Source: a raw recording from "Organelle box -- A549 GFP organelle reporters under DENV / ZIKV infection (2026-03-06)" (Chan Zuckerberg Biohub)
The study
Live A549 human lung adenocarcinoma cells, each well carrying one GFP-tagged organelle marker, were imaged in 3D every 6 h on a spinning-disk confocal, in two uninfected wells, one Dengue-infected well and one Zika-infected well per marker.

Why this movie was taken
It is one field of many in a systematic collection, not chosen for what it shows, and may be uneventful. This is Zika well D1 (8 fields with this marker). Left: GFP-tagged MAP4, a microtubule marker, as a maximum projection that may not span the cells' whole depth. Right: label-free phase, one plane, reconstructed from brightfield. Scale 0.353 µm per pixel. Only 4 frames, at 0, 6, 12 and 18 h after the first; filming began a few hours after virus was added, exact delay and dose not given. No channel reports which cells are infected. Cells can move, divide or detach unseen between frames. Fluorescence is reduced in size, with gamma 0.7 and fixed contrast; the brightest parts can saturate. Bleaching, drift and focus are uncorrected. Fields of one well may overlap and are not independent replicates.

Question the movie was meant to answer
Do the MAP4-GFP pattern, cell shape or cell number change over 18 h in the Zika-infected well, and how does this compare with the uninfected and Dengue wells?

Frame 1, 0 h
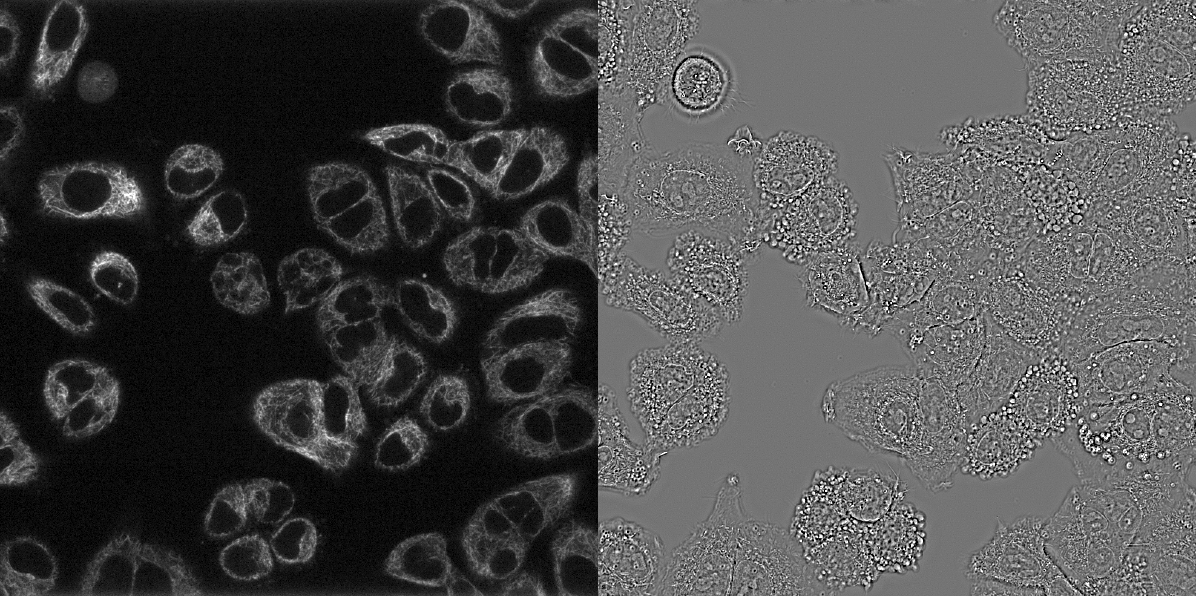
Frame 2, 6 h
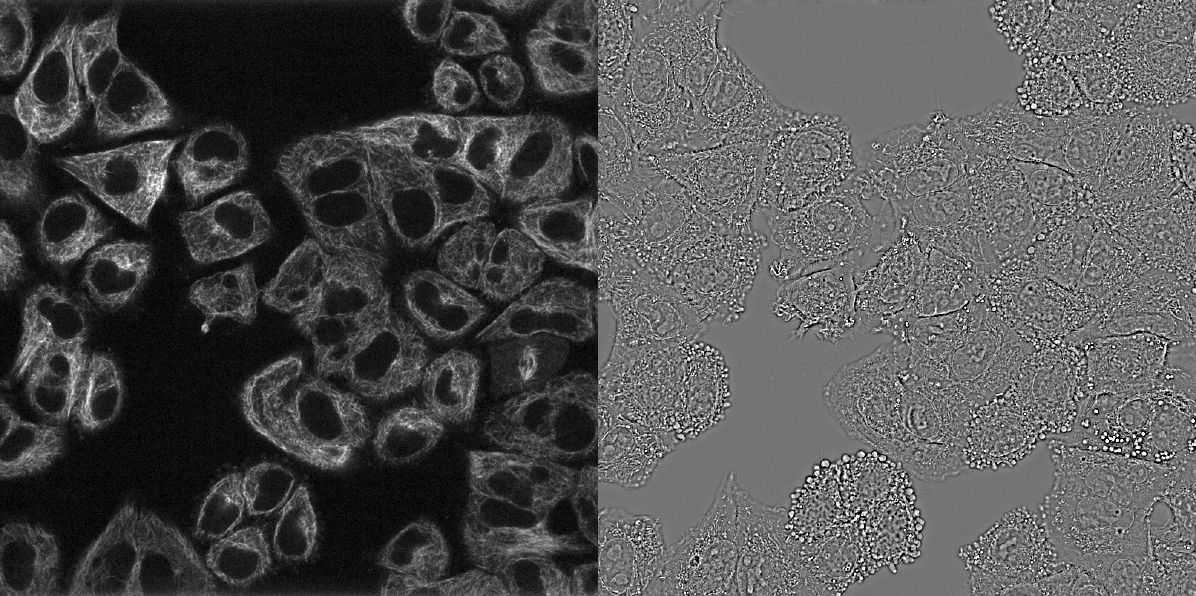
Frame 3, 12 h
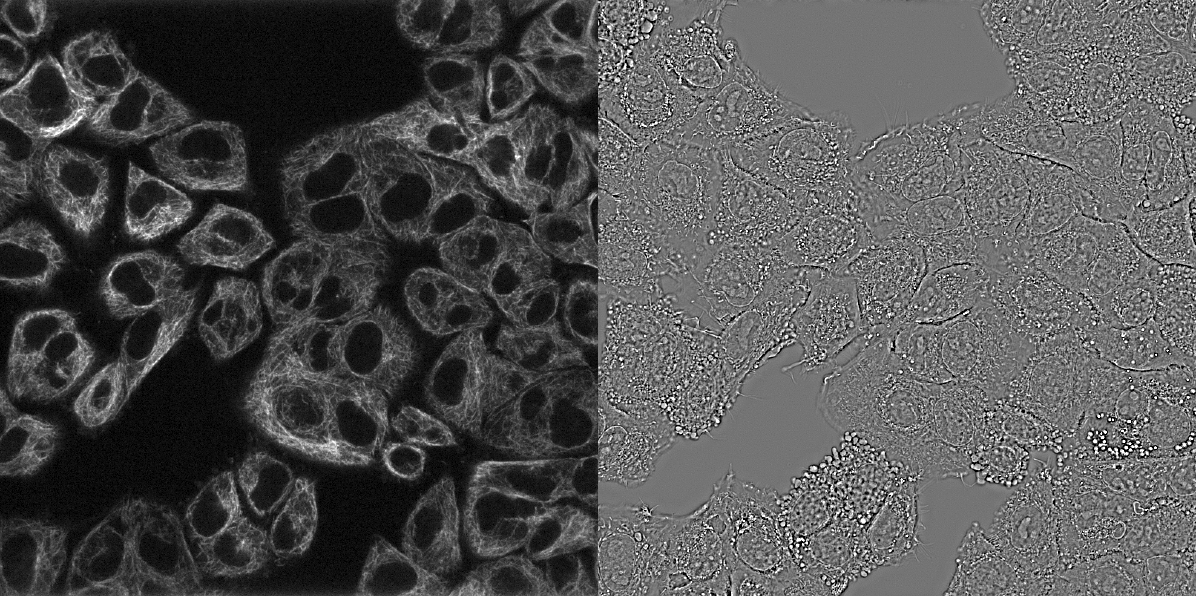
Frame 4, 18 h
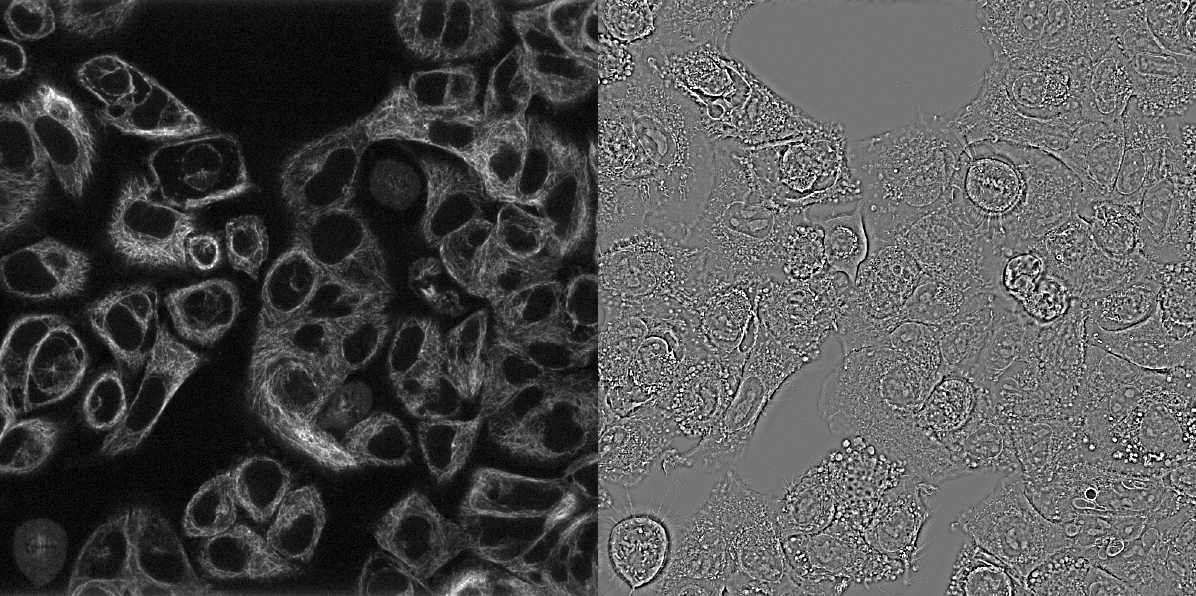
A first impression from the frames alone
Cytoplasm cleared of MAP4 filaments within 6 h, leaving edge bundles and a closed shell around a central body. At 12 h this cell has an ordinary network with an indented nuclear void and a sparser zone beside it. At 18 h nearly all cytoplasmic filaments are gone. Thick bundles follow the cell edge, and a fine round shell encloses a dark void plus a crescent holding a small focus. Neighbours in the same frame keep dense networks, so focus or bleaching is a poor explanation. Zika is known to build perinuclear microtubule cages, but a cage does not require the rest of the network to vanish. The cell may have lost its free microtubules and kept only stabilised ones, or swollen ER or one vacuole may have pushed them to the edge and centre, or MAP4 may have come off microtubules that are still there. These routes differ in mechanism and the movie cannot separate them.

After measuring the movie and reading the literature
Zika-well cell probably hollowed by large vacuole
One lung cell in the Zika well lost its microtubule marker from most of its interior within six hours, most likely because a large vacuole formed there; walls like those of vacuoles also rose at the last time point in all three Zika fields examined, all from one well, but whether microtubules were pushed aside or dissolved is untested.

What could not be tested comes first: there is no membrane marker, tubulin stain, infection marker, z-stack or frame between 12 and 18 h, and I made no blind per-cell count. The cause is therefore inferred.

The hollowed cell is real, one cell measured. At 12 h it has an ordinary MAP4 network and an indented nuclear void. At 18 h, in an outline of nearly the same area, 64% of cytoplasmic pixels are near background and one connected void covers 324 of 688 µm2. The outer 2 µm keeps its signal, while everything deeper than 4 µm falls close to nuclear darkness. Same-frame neighbours are normal, so bleaching or field-wide defocus does not explain it. A maximum projection cannot hide a bright network lying inside its slab, but filaments above or below it would be missed.

A vacuole is the best explanation. Sharp phase walls, absent at 12 h, run along the void borders, and the void lacks diffuse MAP4 (0.008, against 0.0105 in the nucleus and 0.045-0.088 in rounded cells). Freed MAP4 should have hazed a normal cytosol unless degraded. The upper-left neighbour has smaller walled voids.

Several measurements go against a simple story. The rim does not brighten (0.167 to 0.158) and projected MAP4 drops 39%, so filaments were not shown to be pushed to the edge; some may have dissolved or left the slab. Phase texture in the void is only a little smoother than cytoplasm (40 or 36 against 44). A few MAP4 specks remain there. The whole shell is barely larger than the 12 h nuclear void.

It is not unique. Long phase-wall segments at 18 h number 30, 37 and 20 in three of three Zika fields, against 4 and 0 in two uninfected fields and 7 in one Dengue field. The order holds at all six settings, but ZIKV3 leads only 1 to 0 at the strictest. Hand-picked crops show the ring form clearly in about 3 of 8 Zika cells, smaller vacuoles at two Dengue sites, and one uninfected cluster with GFP-dark pockets lacking heavy walls. The Zika fields share one well, so a well effect is open.

Both parts have precedents. A microtubule cage around the nucleus and replication vesicles is reported in Zika-infected A549 cells (PMC13288479), and ER-derived vacuolation with paraptosis-like death is an established Zika effect (PMC6971992; PMC7508361). The dataset has no paper. What remains is a live example of both in one cell. An ER marker, tubulin and viral RNA staining, and short-interval z-stacks would decide vacuole origin and the fate of the filaments.

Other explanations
1. Microtubules disassemble as the primary event (about 12%). For: lost projected MAP4 without rim gain; surviving rim bundles and shell. Against: released MAP4 should haze the cytosol. Spreading the lost signal over the void would give roughly 0.09 units per pixel, or 0.045 over the whole cell (crude arithmetic), whereas 0.008 is read; new phase walls also need a compartment. Degradation would evade this test, and the rounded reference cells differ in thickness and expression. Disassembly accompanying vacuole growth is not excluded. 
2. MAP4 detaches from intact microtubules (about 2%): same missing haze. 
3. Non-ER vacuole, such as macropinosome or endolysosome, or a well-wide stress (about 25%, inside the 80% for vacuolation): not separable here; one Zika well only. 
4. Local focus or slab effect in this cell (about 3%): same-frame neighbours are normal and phase changes too, but no z-stack is available. 
5. Mistaken identity between frames (about 3%): would remove the 6 h timing, not the hollow structure. 
6. Look-alike in uninfected cells: uninfected1_3 has a cell cluster with several GFP-dark pockets, without heavy phase walls.

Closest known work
Nearest opened: PMC13288479 (passages): Zika and West Nile in A549; replication vesicles cluster on one side of the nucleus, and a microtubule cage surrounds both. Same cell line, virus and cage topology; differs: fixed immunofluorescence; vacuole hits were not among the matched passages. PMC6971992 (passages): review summarising Monel et al. 2017, extensive ER-derived vacuoles and paraptosis-like death in Zika-infected cells by time-lapse and EM. Same: massive vacuoles; differs: passages read do not describe microtubules. Monel itself (PMC5470047) is not in the collection, not read. PMC7508361 (passages): Zika-infected myoblasts, strong vacuolisation by EM at 48 h; other cell type. PMC13517270 (passages): microtubule cage round the Zika replication compartment in 92% of infected cells, SNB-19. PMC10766649 (passages): tubulin gathers perinuclearly in Zika-infected Huh7. PMC5340982 (id from memory) not available, not read. What is left as new: only a live MAP4 view of one cell, with similar ones by eye, in which both features appear together.

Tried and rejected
Bleaching, field-wide defocus and display scaling (normal neighbours, stable background). MAP4 release into cytosol (void as dark as the nucleus), with the degradation caveat. Smooth phase texture as a vacuole test: came out weak (SD 40 or 36 vs 44; 12 h nucleus 30), not relied on. Rim brightening as a displacement test: came out negative (0.167 to 0.158). The wall counter also marks some rounded cells, edges and debris, and is not a cell count; it is not normalised, but coverage differences (0.58-0.86 of the frame at 18 h) are too small to make the Zika excess. ZIKV_4, uninfected1_7, uninfected2_3 and DENV_2 were not opened.

